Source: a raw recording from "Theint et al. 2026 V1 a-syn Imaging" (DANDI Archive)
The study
Lewy body dementias involve alpha-synuclein aggregates in cortical neurons and impaired visual perception. Thy1-jRGECO1a mice were injected in primary visual cortex (V1) with alpha-synuclein pre-formed fibrils, which seed aggregates, or a control solution, and imaged awake through a cranial window over the following months.

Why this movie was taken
It is one of many recordings of spontaneous or visually evoked activity, not chosen for what it shows. Mouse 969, awake and head-fixed, 4 months after injection; fibrils or control is not stated. Upper layers of V1, depth not given. Left: fluorescence of jRGECO1a, a red calcium indicator that brightens in neurons and their processes when they fire; it does not report aggregates. Right: same field, dF/F against each pixel's 30th percentile in this clip, black 0% to white +69%; faint flickering grain is photon noise. By protocol, gratings drifting in one of 8 directions were shown to the opposite eye for 1 s, with 3 s gray between; onsets and directions are not in the file. The clip is an excerpt (raw frames 639-1238 of 1500, 10 Hz), 4 frames averaged, 0.4 s per frame, 0 to 59.6 s. Pixels 1.1 µm. Averaged frames rigidly aligned; motion in depth remains, bleaching uncorrected. The picture may be rotated or mirrored.

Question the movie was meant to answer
Which neurons and processes change in fluorescence during grating viewing, when, and how strongly?

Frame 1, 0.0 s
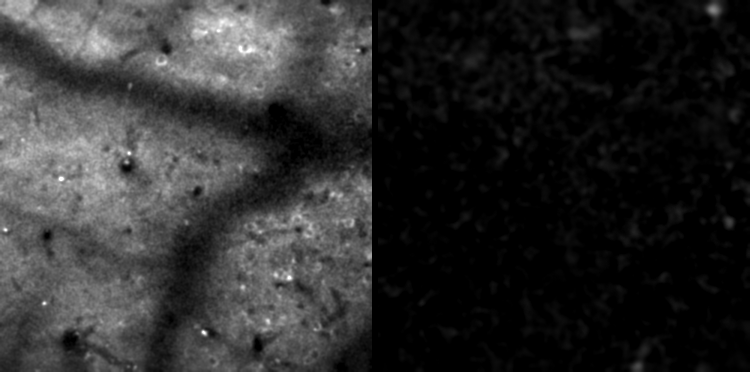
Upper-layer V1 is close to rest here: jRGECO1a sits near its baseline across most of the field, and only a few small patches are modestly raised. The strongest, about 30% up, lies near the field's edge across the main vessel; weaker ones lie in the cluster of ring-shaped somata and at the border on the lower-branch side. They may be the tails of earlier firing or ongoing activity, and one frame cannot separate these.

The diffuse glow is neuropil, the mesh of dendrites and axons from many labelled neurons. Thy1 drives expression mainly in excitatory pyramidal cells (PMC6181368), whose bodies appear as small rings because the indicator is largely kept out of the nucleus. Most of the clear rings crowd into one cluster beside the lower branch of a large vessel, which is probably at the surface and shadows the cortex beneath. Compact, steady bright specks could be indicator stored in lysosomes, as reported in these mouse lines (PMC6181368), or autofluorescent pigment; they cannot be read as alpha-synuclein aggregates.

When a neuron spikes, calcium enters through voltage-gated channels and jRGECO1a brightens quickly, then fades fast: the half-decay in Thy1 lines was 0.11-0.18 s under anaesthesia (PMC6181368). V1 neurons generally prefer particular orientations or directions, so each grating should recruit a different sparse subset, over background firing that also varies with arousal and running.

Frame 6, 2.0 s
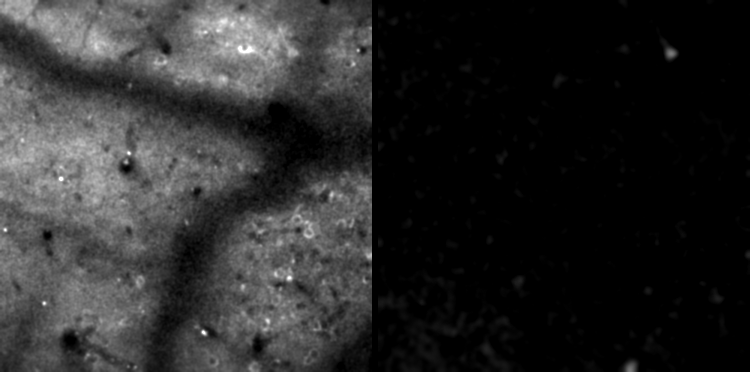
A brief wave of activity swept most of this V1 patch and then collapsed, leaving a few neurons active. Diffuse fluorescence built up from about 0.8 s, peaked near 1.2 s at roughly 10% above baseline, and was slightly below baseline by 2.0 s. The rise over the vessel was proportionally as large as in the tissue beside it, so part of this diffuse signal is scattered or out-of-focus light and cannot be assigned to the neuropil at each point. Many dendrites and axons driven together by a grating, or a shift in arousal, could produce it; stray screen light could add to it. Steady specks keep most of their contrast, so a depth shift is not needed.

Single neurons kept their own timing. Across the main vessel from the dense cluster of rings, one soma with a tapering process, probably a dendrite, appeared by 1.2 s and was still bright at 2.0 s, after its surroundings had faded, so it probably kept firing. A neighbouring elongated structure peaked with the wave and disappeared. The border patch dimmed, then brightened again by 1.6 s, suggesting renewed firing; the one in the ring cluster faded within 0.4 s, as the tail of earlier activity would.

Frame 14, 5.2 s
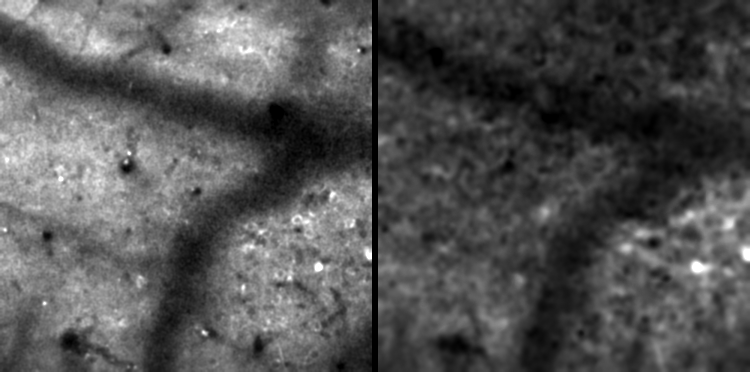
After about two quiet seconds, this V1 patch enters a second, stronger and longer wave, centred on the cluster of ring-shaped somata. The neuron with the tapering process and the border patch had faded by 2.4 s, and two other somata, one on each side of the lower branch, were only weakly active at 3.2 s. Neuropil then rose abruptly between 3.6 and 4.0 s and was still high at 5.2 s, about 25% up in the cluster, 10% across the main vessel and 8-18% over the vessel itself, so much of the cluster rise arises locally. A soma at the field's edge was already saturated at 4.0 s; another inside the cluster was active from 4.0 s and reached the display limit at 5.2 s, suggesting continued firing.

The two waves peak 4.0 s apart, at 1.2 and 5.2 s, as the grating cycle would predict, but this one begins early for that timing and lasts longer, so arousal or movement probably contributes. Steady specks lose contrast from 4.0 s and are clearly dimmed by 4.8-5.2 s, so the plane probably shifted in depth; some of the rise, and some newly bright structures, may be tissue coming into focus.

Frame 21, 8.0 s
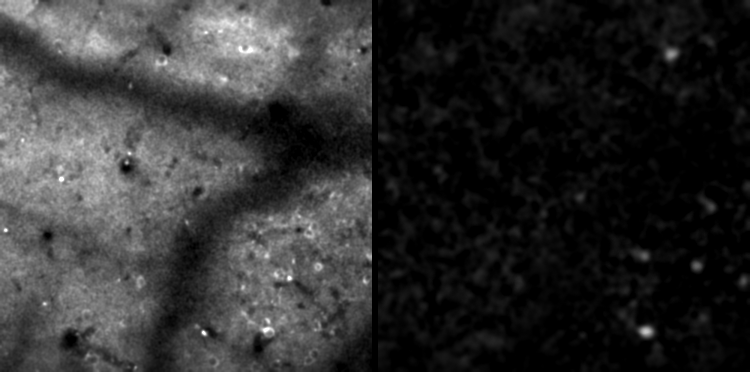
The broad wave ends and V1 switches to sparse firing, with separate neurons active over quietening neuropil. Neuropil around the ring cluster fell by about half from 5.6 to 6.4 s and reached baseline only by 8.0 s. The saturated cluster soma lost about half its signal between 6.0 and 6.4 s, just as a steady speck near it reappeared. The plane had therefore probably shifted back, so some of the second wave's brightness was likely focal, as was perhaps the elongated structure at the edge at 6.4 s.

By 7.2 s several somata were active. Across the main vessel, the neuron with the tapering process fired again from 6.8 to 8.0 s, strongest at 7.6 s, and a cluster neuron showed a process pointing toward the vessel. Low in the cluster, one neuron faded by 7.6 s while its neighbour became bright and was the most active cell at 8.0 s, suggesting staggered firing. This activity comes about 2-3 s after the 5.2 s peak, when no grating would be due if the 4 s spacing of the first two peaks holds, and it lacks broad neuropil recruitment, so spontaneous firing is the likelier reading.

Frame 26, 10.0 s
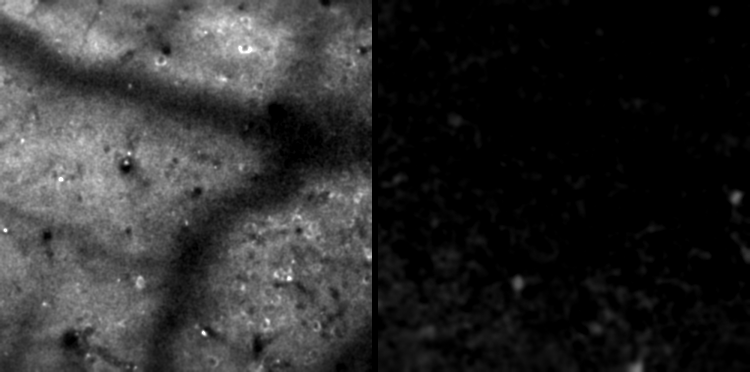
V1 falls nearly silent, then gives a third, weaker population wave in which one neuron outlasts the rest. By 8.4 s the previously active somata had almost disappeared. At 8.8 s two structures across the main vessel brightened, one elongated like a soma with a process. By 9.2 s diffuse fluorescence was modestly raised across the patch, over the vessel as much as the tissue, and several cluster somata were active.

A neuron at the cluster's outer edge became bright at 9.2 s and brighter still at 9.6 s, reaching roughly 90% above baseline, after its weakly active neighbour had faded. jRGECO1a decays within a few tenths of a second in these mouse lines (PMC6181368), so it probably kept spiking. By 10.0 s it had dimmed and most of the field was at or below baseline, while a ring-shaped soma across the lower branch remained modestly active.

Steady specks persist, making a large depth shift less likely than in the second wave. The field-wide signal has now peaked at 1.2, 5.2 and 9.2 s, exactly one grating cycle apart each time, so visual drive is the leading explanation for the shared rises, although screen light reaching the detector could follow the same timing.

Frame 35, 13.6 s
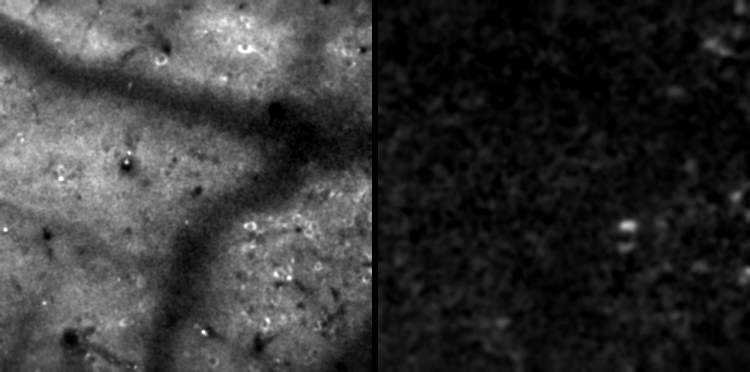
V1 stays sparsely active for about two seconds, then its ring cluster fires together briefly and hands over to a different few neurons. The soma across the lower branch was almost alone at 10.4 s; an edge soma was saturated at 10.8 s, and a low cluster neuron joined it by 11.2 s. The edge soma was dim at 12.0 s, bright by 12.4 s and saturated again at 12.8 s, suggesting separate bursts, though it could slip in and out of view at the border.

At 12.0 s a thin branching process lit up faintly near a cluster soma, probably a dendrite, and was gone by 12.4 s. Several somata were then weakly active; at 12.8 s many brightened together with the local neuropil, about 17% up, while neuropil elsewhere rose only 2-8%. Steady specks persist, so shared firing is more likely than refocusing.

By 13.6 s most of that activity had collapsed, and two adjacent patches, probably neighbouring somata, had brightened at the cluster's vessel-side margin. The field as a whole peaked weakly at 13.2 s, again 4.0 s after the previous peak, so this local burst coincides with a probable grating.

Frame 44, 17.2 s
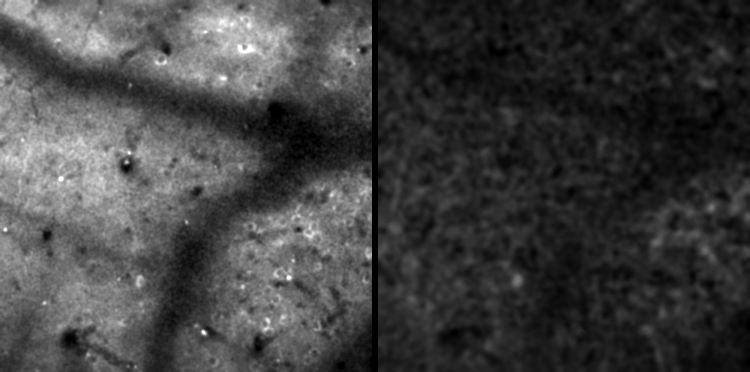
V1 returns to sparse, staggered firing over quiet neuropil for about three seconds, then shifts to a weak, diffuse rise. The paired patches at the cluster's vessel-side margin had largely faded by 14.4 s, but the upper one was modestly active again from 14.8 to 16.4 s. Several cluster somata and two neurons across the main vessel lit up at 14.8 s, and most had dimmed by 15.2 s, when two edge somata were brightest. One of the neurons across the main vessel brightened again at 16.4-16.8 s, suggesting a separate burst.

By 17.2 s fluorescence has risen by about 7-13% almost everywhere, over the vessels as much as the tissue, so this is a field-wide signal rather than a cluster response. Within the cluster, thin strands outshine somata, as shared dendritic or axonal activity would produce. Steady specks keep their contrast, so a depth shift is not needed. The ring-shaped soma across the lower branch is active again.

The rise peaks 4.0 s after the one at 13.2 s, extending a sequence that has now held for five peaks, so grating drive is likely.

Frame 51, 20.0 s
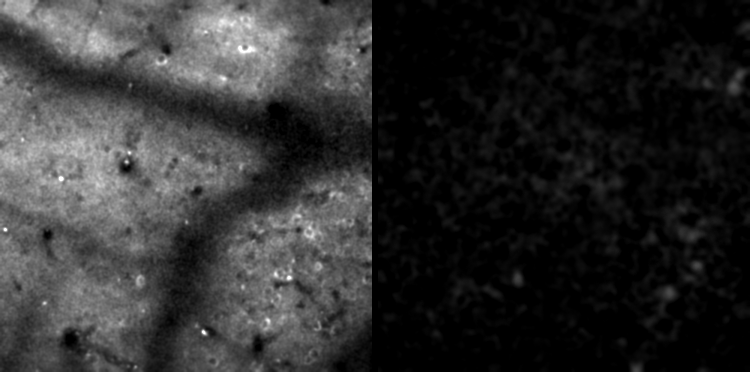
V1's diffuse rise dies away into near silence, then a brief second rise comes with strong firing in a few neurons. Fluorescence stays raised at 17.6 s; by 18.0 s it has dropped around the ring cluster but lingers across the lower branch, and by 18.4 s almost everything, vessels included, is about 4% below baseline. Steady specks do not dim with it, so the loss is in the diffuse light rather than from a weaker laser or defocus.

An edge soma saturates at 18.8 s and stays so at 19.2 s, when fluorescence is modestly raised across the field, a border soma with a short process is also saturated, and a neuron across the main vessel is bright. Across the lower branch, a thin straight process, a dendrite or axon, lights up and is gone by 19.6 s; brief activity or momentary passage through focus could explain it. Most signals have faded by then, but the ring-shaped soma there brightens again, suggesting renewed firing, and some cluster somata remain weakly active at 20.0 s.

The 17.2 s rise keeps the 4 s sequence, whereas the one at 18.8-19.2 s falls midway between its peaks, so spontaneous or arousal-related drive probably produced this second burst.

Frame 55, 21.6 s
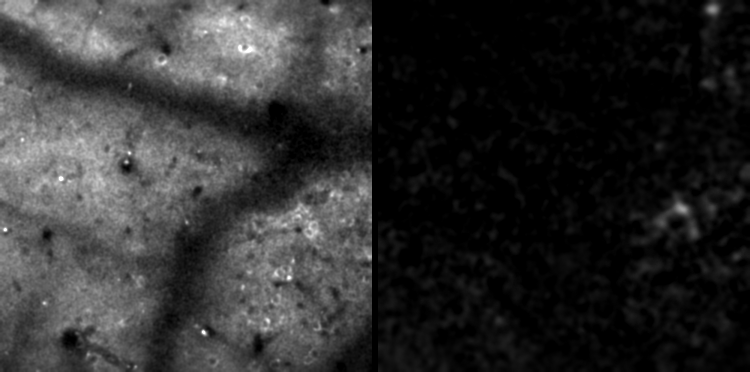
A single neuron dominates V1 here: one soma in the ring cluster fires a strong burst over almost silent neuropil. It goes from near baseline at 20.0 s to saturated at 20.4 s, then dims stepwise to about 48% at 20.8 s and 28% at 21.2 s. jRGECO1a has a half-decay below 0.2 s in anaesthetised Thy1 lines (PMC6181368), so this slow fall suggests spiking that tapered off as well as clearance. Its neighbours barely respond, so refocusing is an unlikely cause.

Across the main vessel, another neuron brightens at 20.8 s, peaks at 21.2 s as the first fades, and is weak by 21.6 s. Fluorescence rises by 4-12% across the field at 21.2 s, vessels included, exactly 4 s after the 17.2 s peak, so this neuron rises with a probable grating whereas the dominant burst came before it.

By 21.6 s the diffuse rise has gone, while branching strands light up at the cluster's vessel-side margin. They may be active dendrites or rims of neighbouring somata; steady specks keep their contrast, which makes a depth shift less likely.

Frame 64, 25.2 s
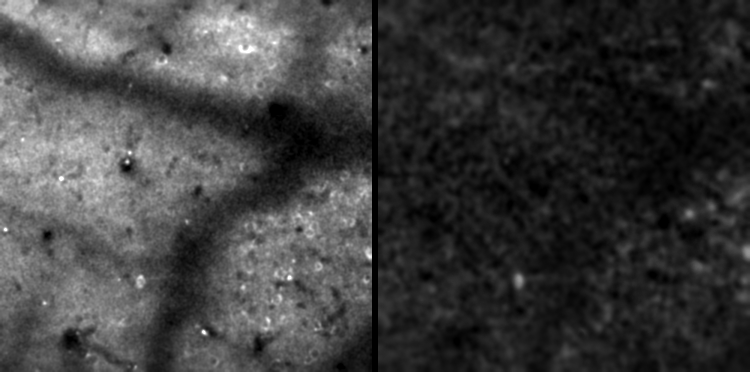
V1 stays sparsely active for about three seconds, then begins another weak, diffuse rise. The whole field first drops about 6% below baseline at 22.0 s, shortly after the last peak, as it did at 18.4 s. At the cluster's vessel-side margin, the strands lost their arms by 22.4 s while a compact patch at their junction persisted to 22.8 s. Calcium often clears faster from thin dendrites than from a thicker body, though a small focus change could also remove the arms. That patch faded by 23.2 s and was active again at 24.0 s alongside neighbours, suggesting renewed firing.

At 22.8 s the edge soma that fired at 18.8 s saturated again and another soma across the main vessel peaked; both remained visible at 23.2 s although the surrounding fluorescence had hardly risen.

Fluorescence rises faintly across the field at 24.8 s and by 5-13% at 25.2 s, most over the vessels, so scattered, out-of-focus or stray light contributes. The ring-shaped soma across the lower branch, weak earlier, is now bright. Field-wide peaks at 13.2, 17.2, 21.2 and 25.2 s keep an exact 4 s spacing, as gratings would; the single-cell firing at 22.8 s falls between them.

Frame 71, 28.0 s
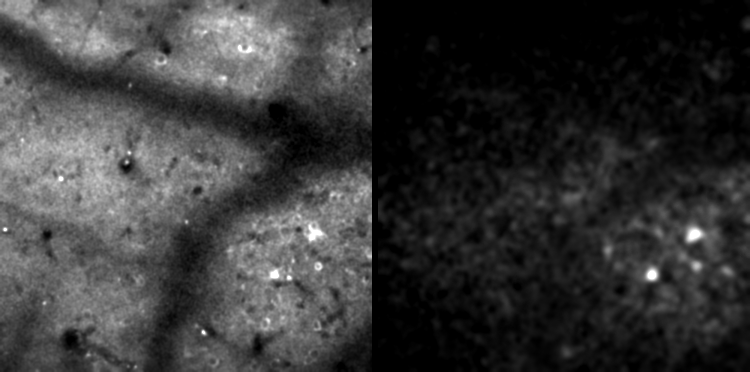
V1's weak diffuse rise ends, and after a quiet interval the ring cluster starts a strong local burst. At 25.6 s the cluster's outer-edge neuron is briefly bright, late in the rise. By 26.0 s nearly the whole field, vessel included, has dropped below baseline; steady specks do not dim, so the loss is in diffuse light. At 26.4 s the cluster and its edge somata are modestly active over quiet surrounding neuropil, and at 26.8 s an edge soma saturates while several cluster somata brighten.

One cluster soma is active from 26.8 s, stays modestly raised to 27.6 s, then saturates at 28.0 s, suggesting faster spiking added to earlier firing. A second, faintly active at 26.8 s, reaches saturation from near baseline within 0.4 s. Neuropil rises about 16% around them and 5-6% across the lower branch, but hardly beyond the main vessel. A faint arched strand beside them may be an active dendrite. Steady specks persist, favouring firing over refocusing.

The burst comes nearly a second before the next peak expected from the 4 s sequence, and it is local where those peaks are field-wide, so local recurrent or spontaneous drive explains it better than a grating.

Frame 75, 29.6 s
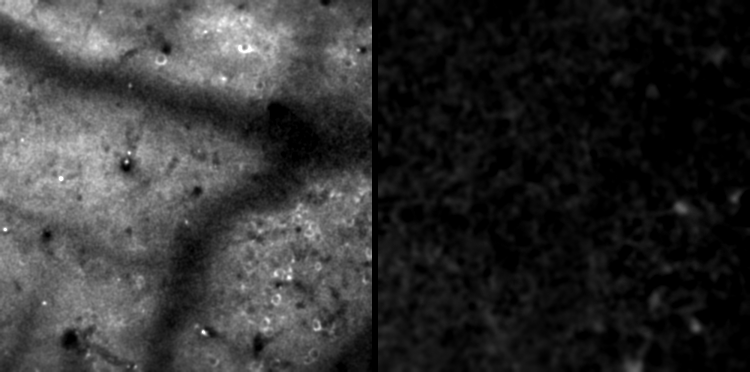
The ring cluster's burst ends within about a second, and its neurons switch off at different times. The upper of the two saturated somata loses about half its signal by 28.4 s and is quiet by 28.8 s, while the lower one dims stepwise through 28.8 s. A weaker neighbour instead brightens at 28.4 s and remains the most active cluster cell at 28.8 s, when an edge soma is also bright. They probably fired later or longer, because the indicator clears within a few tenths of a second in these mouse lines (PMC6181368). Another neuron toward the lower branch joins at 28.4 s and quickly weakens. Local neuropil falls before these last somata, so shared input probably ended while a few cells were still spiking.

At 28.8-29.2 s the local burst gives way to a low, even rise of 5-9% over the whole field, vessels included. It comes about 4 s after the 25.2 s peak, so the rhythm continues beneath the irregular firing. By 29.6 s this too is fading and different patches are weakly active, one with a faint process pointing toward the lower branch. Steady specks keep their contrast, so this change in active cells need not be focal.

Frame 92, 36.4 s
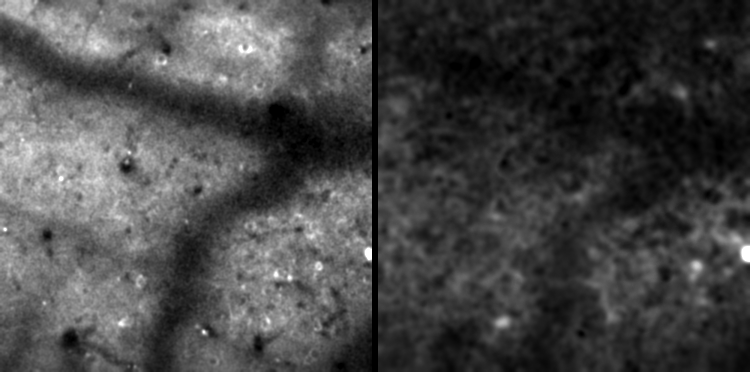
V1 spends more than five seconds firing sparsely, with one weak field-wide rise, then enters a broad wave resembling the second one. Active cells turn over: the compact patch at the cluster's vessel-side margin remains visible to about 31 s, a soma beside the lower branch fires with a faint process at 33.2 s, and a soma at the vessel-side margin saturates briefly at 34.8 s. At 33.2 s fluorescence is about 5% up, and 10% near the lower branch, 4 s after the previous rise; at 34.0 s the whole field drops below baseline, as after earlier peaks.

An edge soma is weakly active at 32.8 s, off at 34.0 s, active again from 34.4 s and saturated from 35.6 s, with an adjoining soma or process bright at 36.0 s, so it was firing before the wave. At 36.4 s neuropil rises on both sides of the lower branch, by 13-18%, as another cluster soma and one across that branch brighten. A faint strand at the vessel-side margin may be a dendrite. Steady specks dim at the same time, so a depth shift probably adds to the rise.

This wave starts about 0.8 s before the next peak the 4 s rhythm predicts, so movement or arousal may have begun it.

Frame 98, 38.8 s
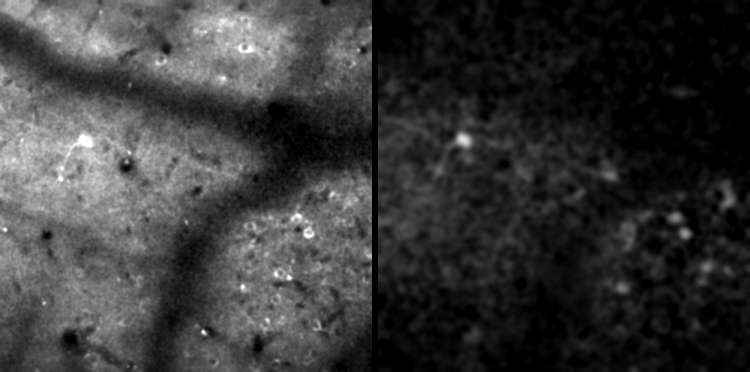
The broad V1 wave comes in two pulses, then collapses and is followed by a different set of firing neurons. Neuropil dips at 36.8 s and rises again at 37.2 s, to about 20% in the cluster, as several cluster somata and one across the lower branch brighten together. The second, larger pulse falls 4.0 s after the 33.2 s rise, when a grating was due. Two neurons across the main vessel are strongest at 37.2-37.6 s, and the neuron at the cluster's outer edge fires with them. The saturated edge soma stays bright through both pulses, suggesting sustained firing, while the soma across the lower branch fades sooner. Steady specks dim at 37.2 s, so some of this pulse may still be focal.

By 38.0 s most signals have gone. At 38.4 s nearly the whole field, vessel included, is below baseline while steady specks and rings look clearer, so the diffuse light has fallen rather than the laser power, and a return to focus probably exaggerates the collapse.

At 38.8 s a previously invisible neuron lights up between the main vessel and lower branch, its soma and thin processes together. This suggests a burst with calcium spread into dendrites; a nearby steady speck persists, making refocusing less likely. A low cluster soma from the wave is active again.

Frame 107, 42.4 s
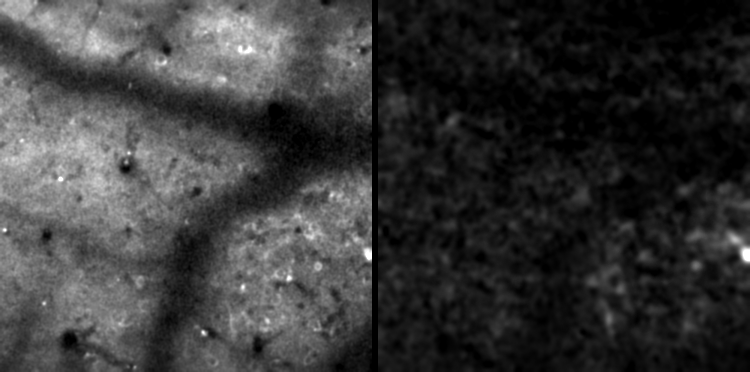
V1 passes firing between individual neurons, with one brief, weak population rise in between. In the neuron between the main vessel and lower branch, the thin processes have largely faded by 39.2 s while the soma is as bright as before, and by 40.0 s it too is nearly gone. The soma probably kept spiking for part of that time, with calcium clearing faster from the thin dendrites. A tapering neuron nearer the fork peaks later and is still active at 40.0 s, when the border soma on the lower-branch side saturates.

The low cluster soma peaks at 39.2 s, is weak at 40.0 s, then saturates at 40.8 s, suggesting two bursts. The second coincides with a rise in diffuse fluorescence, nearly 20% in the cluster and the tissue by the lower branch, that fades by 42.0 s. It peaks at 40.8-41.2 s, about 4 s after the 37.2 s pulse, as a further grating would predict.

The cluster's outer-edge neuron saturates by 41.6 s, as it did late in the rise at 9.6 s, so it may be visually driven. At 42.4 s the edge soma from the broad waves is saturated again, with an adjoining patch. Most steady specks keep their contrast, so firing is a sufficient explanation.

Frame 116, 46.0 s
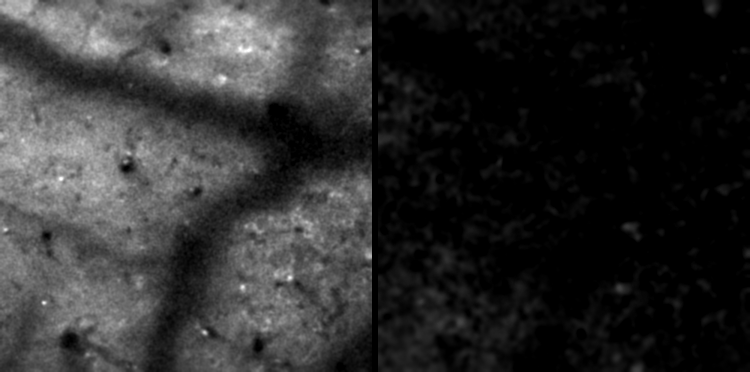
V1 keeps handing firing between single neurons over weak diffuse rises, then most of the patch falls quiet. The edge soma is dim by 43.2 s, when a ring-shaped neighbour farther inside the cluster saturates. The patch adjoining the edge soma outlasts it, so it may be a separate neuron rather than its process. The ring-shaped soma stays saturated at 43.6 s and has lost about half its signal at 44.0 s, as the edge soma saturates again and stays bright to 45.2 s. That suggests alternating bursts, although movement at the border could hide that cell briefly.

Across the main vessel, a neuron lights up at 44.0 s with a thin process, probably a dendrite, and fades by 44.8 s. Diffuse fluorescence rises slightly at 44.0-44.4 s and again, over the vessels too, at 45.2-45.6 s. Only the second fits the grating rhythm, about 4 s after the rise at 40.8-41.2 s, so the first is probably spontaneous.

At 46.0 s nearly all signals vanish together. Steady specks lose about a fifth of their contrast while strands at the cluster's vessel-side margin become clearer, so a depth shift probably exaggerates this silence.

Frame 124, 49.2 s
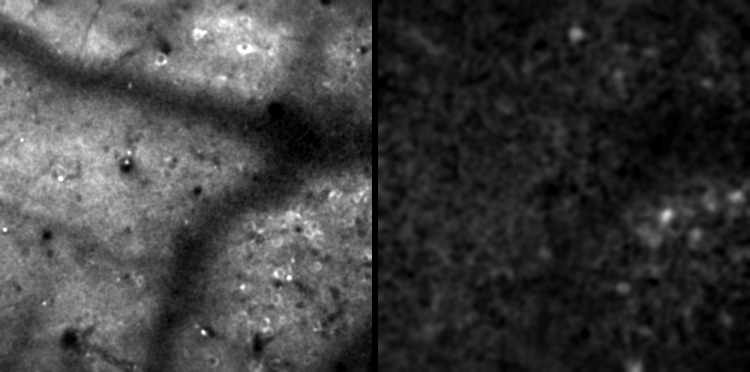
V1's population stays quiet for about two more seconds while a few cluster neurons fire, then a weak, diffuse rise spreads through the patch. The low cluster soma facing the lower branch is active from 46.4 s, saturates at 46.8 s and is still bright at 47.6 s, so it probably spiked repeatedly for over a second. A soma near the field-edge end of the cluster's vessel-side margin joins by 47.6 s, and a low neighbour stands out at 48.0-48.4 s. Steady specks and rings are clear again, so the silence noted at 46.0 s was not only focal; the vessel is also about 5-13% below baseline through much of this lull, so the loss extends to scattered or out-of-focus light.

By 48.8 s fluorescence has risen, one vessel-side soma has saturated, the border soma on the lower-branch side is bright, and another across the main vessel is active; all three dim by 49.2 s. A thin process beside the lower branch, probably a dendrite or axon, lights up only at 48.8 s. The neuron at the cluster's outer edge brightens last, as it has late in earlier rises. The rise comes about 4 s after the 45.2 s peak and extends over the vessels, with specks in focus, so grating drive is likely.

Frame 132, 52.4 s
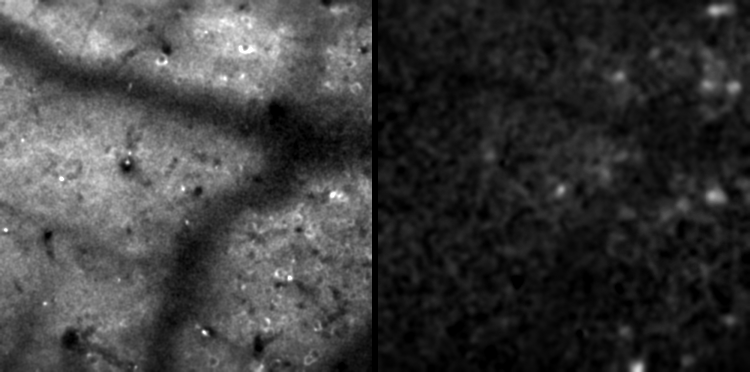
V1's diffuse rise collapses to near silence, and firing then moves across the main vessel to neurons that were quiet in the lull. At 49.6 s the outer-edge neuron of the cluster brightens further and a patch just beside it joins, while the vessel-side soma dims. By 50.0-50.4 s nearly the whole field is back at baseline. One cluster soma stays active through 50.8 s, when a lower cluster soma appears and outlasts it to 51.2 s, suggesting separate bursts.

At 51.2 s a branching strand near the edge across the main vessel lights up with surrounding neuropil, about 11% up there but not in the cluster. Steady specks keep their contrast, so an active dendrite is likelier than movement. Two somata there are bright by 52.0 s; at 52.4 s one has faded, the other is dimmer and a neighbour has joined. The border soma on the lower-branch side saturates at 52.0 s, and at 52.4 s the soma at the field-edge end of the cluster's vessel-side margin is active again, as it was near 48 s. The shared rise is small, about 5-8% across tissue near 52.4 s, close to the time the 4 s rhythm predicts, so some of this sparse recruitment may be a selective visual response.

